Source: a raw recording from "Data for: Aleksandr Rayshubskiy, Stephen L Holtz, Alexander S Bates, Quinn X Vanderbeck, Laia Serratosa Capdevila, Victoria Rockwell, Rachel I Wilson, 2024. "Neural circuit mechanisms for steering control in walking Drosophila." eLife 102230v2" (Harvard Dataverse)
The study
The paper concerns neural control of steering in walking Drosophila. This part of the deposit holds 177 two-photon trials of the central complex from four experimental and four control flies. Labels suggest that pump puffs (presumably ATP) were meant to activate P-EN1 neurons through the ATP-gated channel P2X2 while E-PG compass neurons were imaged.

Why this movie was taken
It is one control trial of many, with P2X2 but no P-EN1 driver (inferred), for comparison with flies in which P-EN1 can be activated. The fly is alive, inferred to be tethered on a ball. Top: green is inferred GCaMP6f in E-PG neurons (brighter when calcium rises); magenta is the red detector, source unknown. Bottom: green dF/F of the same field, black-red-yellow-white for 0 to 2.1, relative to each pixel's 20th percentile. 250 frames, 0.2421 s each, 0 to 60.5 s. Inferred puffs at 1.9, 10.9, 20.3, 30.2, 39.9 and 50.4 s; substance, dose and site unrecorded. Each frame averages 3 volumes of 16 planes, so depths overlap. Spatially smoothed; no motion correction, so brain movement can change dF/F. Neuropil unnamed, orientation and scale unknown; walking not shown.

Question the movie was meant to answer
Where and when does the E-PG calcium signal change during the trial, and does any change relate to the puffs when P-EN1 neurons lack the driver?

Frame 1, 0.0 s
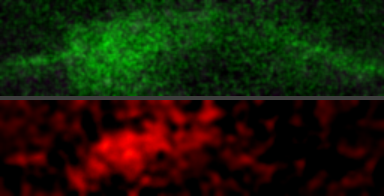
E-PG neurons are the fly's compass cells. In other work, each receives input in one wedge of the ellipsoid body and sends its axon to the protocerebral bridge and the gall. Ring-neuron inhibition and recurrent excitation confine their activity to one "bump" in the ellipsoid body, repeated in each half of the bridge, whose position tracks heading. As the fly turns, P-EN1 neurons combine E-PG input with turning signals and return excitation to shifted E-PG wedges, moving the bump. ATP puffed onto P-EN1 cells expressing P2X2 can impose such a shift; here, without the driver, a puff should reach no P2X2-bearing P-EN1 cells, so any locked response would point to pressure, movement, leaky expression, sensation or chance.

Before the first puff, the E-PG population is already unevenly active: GCaMP is brightest in one broad flank of the arched neuropil, and dF/F is raised there and toward the arch's middle while the opposite flank stays mostly near baseline. That flank is still visible in raw GCaMP, so its fibres are labelled but probably quieter. This fits a spontaneous compass bump, though one frame with blended depths cannot show that it tracks heading, nor rule out a brain shift.

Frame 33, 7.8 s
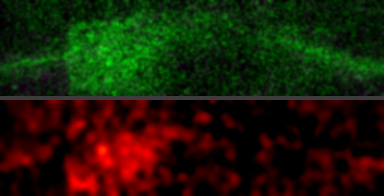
The E-PG population swings between the flank and the arch's middle, fades, then regains the flank. By 0.7–1.2 s, before the first puff, the strongest dF/F has moved toward the arch's middle, so the puff cannot have started that shift. It is back in the flank at 1.7–1.9 s, as the puff arrives. It then weakens from 2.2 s with a brief rebound near 3 s, leaving weak activity over the middle, and by 3.9 s the flank is close to its quiet level and stays there until about 5.6 s. Activity returns at 5.8 s as a band reaching toward the arch's middle, drops to the flank's lower part by 6.3–6.8 s, and fills the flank from 7.0 s.

GCaMP6f decays faster than a fade of nearly two seconds, so E-PG firing probably declined gradually or moved among wedges. No comparably strong peak appears elsewhere, favouring a weakened bump or one hidden by blended depths or the imaged edge; in other work bump amplitude varies with turning speed (PMC5440168). Thin dF/F rims along the whole arch at 4.9–5.8 s come with a real displacement of the neuropil, but the flank's dimming began before it. One puff followed by dimming does not establish a response.

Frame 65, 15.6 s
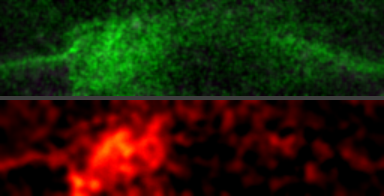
The E-PG population loses its flank activity again before the second puff, then rebuilds it to a peak about twice as strong as the one near 7–8 s. By 9.0 s only weak dF/F remains along the flank's lower part, and by 10.4 s the whole arch is near baseline, with no rival peak. Such a collapse needs no puff, which weakens the case that the first puff caused the earlier fade. The bump has probably weakened again or moved to wedges hidden by blended depths.

At 11.2 s, within about 0.3 s of the puff, E-PG calcium starts to rise, and by 11.7 s it forms a modest band from the flank toward the arch's middle, also visible in raw GCaMP. Activity passes through mid-flank at 12.6 s and retreats to the lower flank by 13.1 s. It strengthens there, surges across mid-flank and the lower outer corner at 14.8–15.1 s, and is already falling at 15.6 s. This fits a bump re-forming and shifting, perhaps as the fly turned. The timing of the band permits a puff effect, but the first puff preceded dimming and the main peak comes about 4 s later. The near side fibre brightens with the flank's peak, as the axons of active E-PG cells would.

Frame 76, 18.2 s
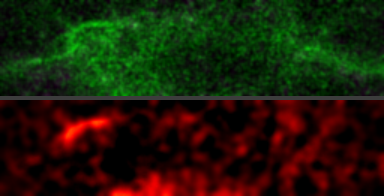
The E-PG population's raised calcium leaves the body of the flank and settles along its lower margin, with no puff in this interval. The move is quick: by 16.0 s the upper flank has faded, and by 16.5 s the strongest dF/F lies at the cut-off lower edge. It stays there through 17.9 s, then weakens and spreads slightly inward along that edge at 18.2 s, as raw GCaMP in the flank also dims. The bump has probably moved into neighbouring wedges, perhaps partly outside the imaged region, before losing strength. The faint, patchy rise on the far flank at 18.2 s is too weak to call a new bump.

From 16.5 s a thin rim also brightens over the flank's upper border while the near side fibre's dF/F fades. The rim is a discrete tract that curves over the flank and runs down toward the active lower edge, and the neuropil is hardly displaced while it is bright. It is therefore probably calcium in neurites of the E-PG cells now active at the lower edge, while the cells feeding the side fibre have quietened. A change in depth cannot be fully excluded.

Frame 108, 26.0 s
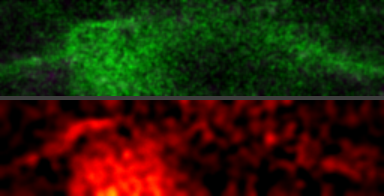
The E-PG population's activity leaves the near flank, surfaces weakly on the opposite side twice, and then rapidly re-forms where it began. From 18.4 s the lower-edge patch slides inward beneath the arch, and by 19.7–19.9 s modest dF/F covers the far flank while the near flank is at its quiet level. This fits a bump travelling through wedges below the imaged edge. It fades by 20.2 s, just before the third puff, and most of the arch stays quiet through 22.1 s, so this puff evokes no obvious prompt rise.

At 22.6–23.6 s the whole neuropil is displaced, so the thin outlines that light along the arch then are largely movement. At 23.8–24.3 s the displacement has mostly ended, yet raw GCaMP in the arch's middle and far flank stands roughly 50–70% above its quiet level while the near flank stays dark. E-PG cells there have probably fired, for less than a second.

From 24.8 s calcium climbs along the near flank's lower edge, joined from 25.3 s by the rim tract, and at 26.0 s it enters the lower flank. Coming at least 4.5 s after the puff, this is probably spontaneous: a bump returning through hidden wedges, or recurrent excitation rebuilding one.

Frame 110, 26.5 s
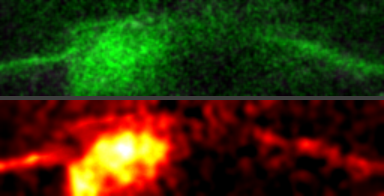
The E-PG population's re-forming activity surges into a strong, compact peak within half a second. At 26.0 s, calcium was modest and greatest along the flank's lower edge. By 26.2 s it rises through the flank's body, and by 26.5 s dF/F nears the top of its scale in mid-flank, in a band running from the lower outer corner toward the arch's middle. Raw GCaMP brightens in the same place, so E-PG firing has probably increased sharply. The arch's middle and most of the far flank stay near baseline, as expected if recurrent excitation amplifies one group of wedges while inhibition holds the rest down. The upward spread could also be a bump moving between wedges as the fly turns.

This surge comes about 6 s after the third puff, so it is probably spontaneous. Side fibres brighten on both sides, even beside the quiet flank. Neighbouring E-PG wedges are known to send axons to opposite halves of the bridge (PMC9477501), so one local bump can be expected to light fibres on both sides; with little displacement of the neuropil here, axonal calcium is the likelier reading than brain movement.

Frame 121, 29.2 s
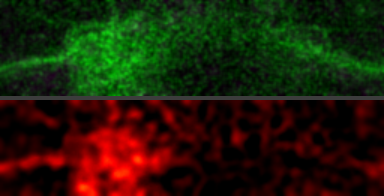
The E-PG population holds its compact peak for nearly two seconds, then loses most of it in about one, again with no puff in the interval. From 27.0 to 27.7 s the strongest dF/F leaves the flank's lower edge and leans toward the arch's middle, weakening slightly overall, while a small active patch stays at the lower outer corner. This may be a small bump shift between neighbouring wedges during a turn. At 28.2 s activity fills the flank's body again, so the drift does not continue.

By 28.7 s calcium has dropped sharply, and by 29.2 s only patchy, modest dF/F remains: mid-flank dF/F falls from about 1.3 at 28.4 s to 0.6. A fall this quick is compatible with GCaMP6f decay after firing drops steeply. No rival peak appears, so the bump has probably weakened or moved to hidden depths. Raw GCaMP dims too and the neuropil is barely displaced, so falling calcium explains the drop better than movement.

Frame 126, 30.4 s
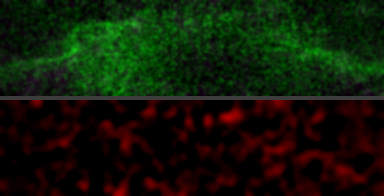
The E-PG population finishes its collapse to baseline just before the fourth puff. Calcium falls in steps over about a second: the flank is still moderately active at 29.4 s, its upper part has faded by 29.6 s, a weak remnant holds low in the flank at 29.9 s, and by 30.1 s only faint, scattered dF/F is left. Raw GCaMP dims across the same flank. The tail could be GCaMP6f decaying after firing dropped, perhaps with brief residual firing in the lower wedges.

Low dF/F here means near each pixel's quiet level, not silent neurons. The far flank's faint patches at 30.4 s barely exceed flicker, so no replacement bump is visible; weakening or hidden depths remain possible. The near side fibre fades with the flank, perhaps through falling axonal calcium or a brain shift.

The puff cannot have caused this collapse. The frame about 0.2 s after it shows no clear response, but that is too early to exclude one.

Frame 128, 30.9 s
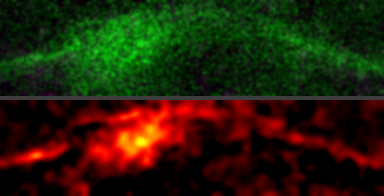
The E-PG population re-forms a compact activity peak within about 0.7 s of the fourth puff, starting from near baseline. At 30.6 s, calcium rises modestly in the inner, upper part of the flank. By 30.9 s it is much stronger across mid-flank and extends toward the arch's middle, while the lower edge stays mostly quiet. Raw GCaMP brightens in the same mid-flank area, so E-PG firing has probably increased, with recurrent excitation rebuilding a bump.

The side fibres on both sides and the flank's upper rim light up only at 30.9 s, as the flank's outline changes. The brain has probably shifted too, but the first calcium rise precedes these signs.

This is the closest match to a puff so far and resembles the rise after the second, yet the first and third gave no such prompt increase. Without the P-EN1 driver, arousal, walking, pressure, leaky P2X2 or chance could explain it; similar surges also arose far from puffs.

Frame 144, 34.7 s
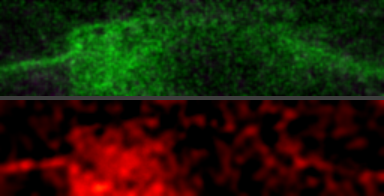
The E-PG population sustains its re-formed activity for about three seconds, moves it outward, boosts it and then loses most of it. Through 32.8 s the peak stays on the inner mid-flank, weakening slightly. The displacement seen at 30.9 s has reversed by 32.3 s while the peak persists, which strengthens the case for real firing rather than brain shift alone.

By 33.5 s calcium has left the part nearest the arch's middle and risen at the lower outer corner. By 34.0 s both this corner and mid-flank are strongly active, with raw GCaMP brighter too. This fits a bump moving between neighbouring wedges and strengthening, probably during a turn, but more than 3 s after the puff it is not tightly locked to it.

By 34.7 s only modest dF/F remains, spread over the lower flank; mid-flank dF/F has fallen to about a third of its 34.0 s value. The drop is compatible with GCaMP6f decay after reduced firing, and the neuropil is hardly displaced, so movement is not needed to explain it.

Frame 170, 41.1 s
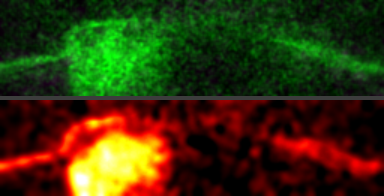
The E-PG population cycles between quiet and activity before the fifth puff, then forms a broad peak about 1.2 s after it, as strong in the flank's body as the one at 26.5 s. Flank calcium is near baseline at 35.7 s, forms a band from the lower outer corner toward the arch's middle by 36.9 s, peaks at 37.4 s, spreads through the lower flank by 37.9 s and is gone by 38.9 s. These changes need no puff and fit a bump that re-forms, shifts and fails.

The next rise also starts without the puff. By 39.4–39.6 s, before it, calcium is climbing along the flank's lower inner edge, and by 39.8 s the upper rim tract has joined. Both keep strengthening while the body stays quiet, as a bump would entering from wedges below the imaged edge. The body is recruited only at 40.8–41.1 s, about a second after the puff, and raw GCaMP brightens with it while the far flank's body stays low.

Rim and lower edge brighten together with little displacement, so they are probably parts of the same active E-PG cells. Flank-body rises now follow three of five puffs, but this one was already building at the edge, so arousal, pressure or leaky P2X2 need not be invoked.

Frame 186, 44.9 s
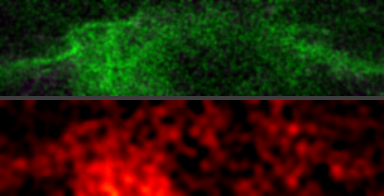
The E-PG population holds its strong peak for over a second, then lets it fade largely in place. Calcium reaches its maximum in mid-flank and the lower outer corner at 41.8 s and is still high at 42.3 s, when the lower inner edge also strengthens again. It weakens through 43.0 s, dips and partly recovers by 44.0 s, falls faster from 44.2 s, and by 44.9 s leaves only modest dF/F low in the flank. Raw GCaMP dims over the same area. This fade is slower than GCaMP6f decay alone, so firing probably waned gradually, as if recurrent excitation lost its drive. No rival peak appears; the far flank's patches at 44.9 s are weak.

The upper rim has dropped to about a third of its brightest by 41.8 s while the flank's body is at its maximum, so rim and body probably belong to different E-PG cells. The near side fibre is brightest with the body's peak and fades with it, as axonal calcium would, and the neuropil is hardly displaced.

Activity after the fourth and fifth puffs lasted a few seconds each time, but without the driver that could reflect arousal, walking or chance.

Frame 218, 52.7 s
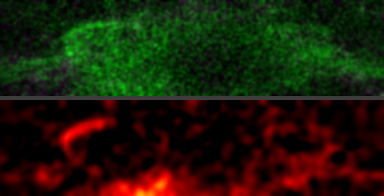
The E-PG population rebuilds its flank activity twice without a puff, then moves it to the lower margin before the sixth puff. Calcium forms a modest mid-flank band at 46.2 s, strengthens to 47.1 s, weakens by 47.9 s, rises again at 48.6 s and fills the lower flank by 48.8 s. By 49.1 s the body has collapsed while the lower inner edge stays active, as a bump would if it moved between neighbouring wedges.

At 50.1 s, about 0.3 s before the puff, the body is quiet and both the inner lower edge and the upper rim are bright. This pairing was also present at 16.5 and 40.1 s and comes with little displacement, so the rim is probably a neurite tract of the cells active at the edge.

The lower body rises modestly at 50.3–50.5 s, starting at or just before the puff, and the edge peaks at 50.8 s. The body is quiet again by 51.8 s; the edge falls to a low at 52.2 s and rebuilds by 52.7 s. The puff may have added to this brief rise, but it did not start it. The far flank's diffuse increase at about 51.3 s is too weak to call a second bump.

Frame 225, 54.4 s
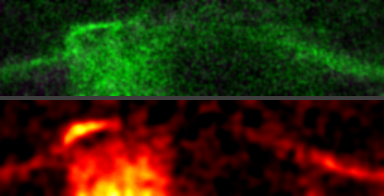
The E-PG population stays active mainly along the flank's lower margin for about 1.5 s, then recruits the flank's body within one frame. From 53.0 to 53.5 s the edge strengthens together with the upper rim; at 53.9 s both weaken together, and at 54.2 s both recover. The neuropil moves only slightly meanwhile, so this shared rise and fall suggests that edge and rim are the arbours and neurites of the same active E-PG cells, rather than tissue moving into view.

At 54.4 s calcium suddenly fills the lower and middle flank, and raw GCaMP brightens there. The rim was already strong and the displacement does not change, so a new brain shift is a poor explanation. A similar edge-to-body sequence occurred at 26.0–26.5 and 40.1–41.1 s. It fits a bump moving in from wedges beyond the imaged edge, or recurrent excitation recruiting neighbours, while the arch's middle stays low.

This rise comes 4 s after the sixth puff, so it is probably spontaneous. The far side fibre sharpens from 53.0 s without comparable far-flank activity. Neighbouring E-PG wedges are known to project to opposite sides of the bridge (PMC9477501), so this is probably axonal calcium from the cells active at the near flank's edge.

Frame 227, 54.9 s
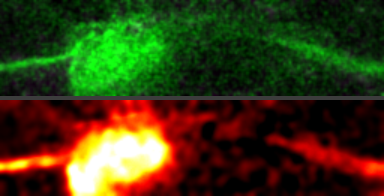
The E-PG population surges within half a second to the strongest peak noted so far, about 4.5 s after the sixth puff. Most of the climb comes in one frame: by 54.7 s activity has spread from the lower margin into mid-flank, and by 54.9 s dF/F reaches the top of its scale in a compact band from the lower outer corner toward the arch's middle. Raw GCaMP brightens over the same area, so firing has probably risen sharply, with recurrent excitation amplifying these wedges while inhibition holds the arch's middle and the far flank's body low.

The lower inner edge dims by about half as mid-flank peaks, and the upper rim falls with it, while the neuropil's position hardly changes. This fits a bump moving from the edge wedges into the flank's wedges better than a brain shift. The near side fibre strengthens with the body, as axonal calcium from the newly recruited cells would.

A peak this large, this late, shows that size alone cannot identify a puff response.

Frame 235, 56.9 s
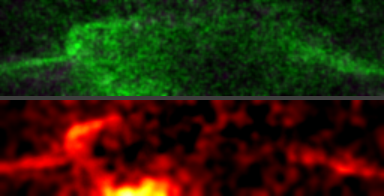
The E-PG population holds its strong peak for just over a second, then loses it from the flank's body in half a second, more than 5 s after the last puff. Through 56.4 s the band stays in place and weakens only slightly, so firing was probably sustained, as in a bump held by recurrent excitation. By 56.6 s the body has dropped to patchy, modest dF/F, strongest low in the flank. By 56.9 s it is near baseline, while the lower inner edge is bright and the upper outer rim returns.

This reverses the edge-to-body change at 53.9–54.9 s: the edge strengthens as the body fails, so the bump has probably shifted back into the edge wedges, whose neurites probably form the rim. The body's calcium signal falls about ninefold in half a second, at least as fast as GCaMP6f releases calcium (half-time about 0.29 s at 20 °C in vitro, PMC5138832). Firing there must have stopped abruptly, and a slight displacement may sharpen the drop. The near side fibre dims with the body, which fits falling axonal calcium. No rival peak appears on the far flank.

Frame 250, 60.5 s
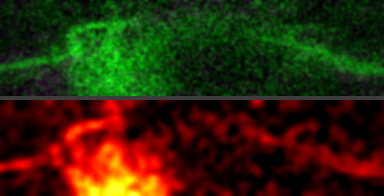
The E-PG population keeps its activity low along the flank's margin for over two seconds, then recruits the flank's body again as the trial ends, about 10 s after the last puff. Through 59.5 s the lower edge stays active, dipping near 57.6 s and rebuilding, and the body is near baseline. The upper rim dips and brightens with the edge while the near side fibre stays faint, as expected if the rim carries neurites of the edge cells and the fibre carries axons of the silent body cells; the neuropil moves little.

At 59.8 s calcium begins to rise through the lower body while edge and rim are still bright, which favours firing spreading into neighbouring wedges. By 60.3 s calcium fills the lower and middle flank, raw GCaMP brightens there and the side fibre returns, while the rim weakens. In the last frame, at 60.5 s, the body is already slightly weaker.

Across the trial, E-PG activity repeatedly collapses and re-forms with no consistent timing to the puffs. Some rises followed puffs promptly, but comparable ones needed none, so this control gives no clear evidence of a puff-driven bump shift.

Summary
E-PG neurons form the fly's compass. In other work, recurrent excitation and inhibition confine their activity to a bump that follows heading, and P-EN1 neurons move it during turns. Here E-PG calcium repeatedly rose and collapsed in one flank of the arched neuropil. It moved to the arch's middle at 0.7–1.2 s, was back in the flank at 1.9 s, was quiet at about 4–5.6 s, returned by 7.0 s and collapsed again by 10.4 s. A band formed from 11.2 s and a strong peak at 14.8–15.3 s, then activity moved to the lower margin by 16.5 s. It surfaced weakly on the opposite side at about 19–20 s and 23.8–24.3 s. Strong flank peaks followed at 26.5–28.4, 30.9–34.0, 41.1–44 and 54.7–56.4 s, and another rise had peaked at 60.3 s. These probably reflect a bump gaining and losing strength and moving among wedges, some hidden by blended depths or the imaged edge. The brain was clearly displaced at about 4.9–5.8, 22.6–23.6 and 30.9–31.6 s. The upper rim's brightening with the lower edge came with little displacement, so it is probably calcium in neurites of the same cells.

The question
Partly answered. The movie shows where and when calcium changed: mostly in one flank, over about a quarter of a second to several seconds. It gives no clear evidence of a puff-driven bump shift. Rises began within about 0.4 s of the second and fourth puffs (11.2 and 30.6 s). The flank-body rises near the fifth and sixth were not clearly started by them: edge activity was already climbing at 39.4–39.6 s, and the body began to rise at 50.3 s, at or just before the puff. The first puff preceded dimming and the third no prompt change. Comparable surges came long after puffs, at 14.8, 26.0–26.5, 54.4–54.9 and 59.8–60.3 s, and moving all six puff times around the trial gives an equal or larger mean flank change about one time in five. Six puffs in one trial cannot exclude a weak effect of pressure, arousal or leaky P2X2, and unmeasured heading limits any claim about shifts.

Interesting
1. E-PG activity changed greatly in strength while returning to one flank. Walking or arousal may set bump amplitude while heading changes little; in other work amplitude varies with turning speed (PMC5440168). Confidence is high for the cycling, low for the cause. Aligning amplitude to ball speed and heading across trials would test this.

2. The opposite flank reached only weak dF/F (about 0.3) here, yet in two other trials of this fly it formed peaks of 0.8–1.1 that alternated with the near flank. It is therefore labelled and able to respond, so in this trial the bump probably rarely went there, perhaps because heading stayed in a limited range. Confidence is moderate. Heading records, separated planes and imaging of the whole ring would show where the bump goes when neither flank is active.

3. Lower-edge activity often preceded recruitment of the flank's body (24.8–26.5, 39.4–41.1, 53.0–54.9 and 57–60.3 s), and at 56.4–56.9 s the sequence reversed. The rim tract followed the edge closely, and the near side fibre followed the body. This fits a bump stepping between neighbouring wedges, each with its own neurites. Confidence is moderate, because a depth shift cannot be fully excluded. A calcium-independent structural label, three-dimensional registration and a larger field would settle it.

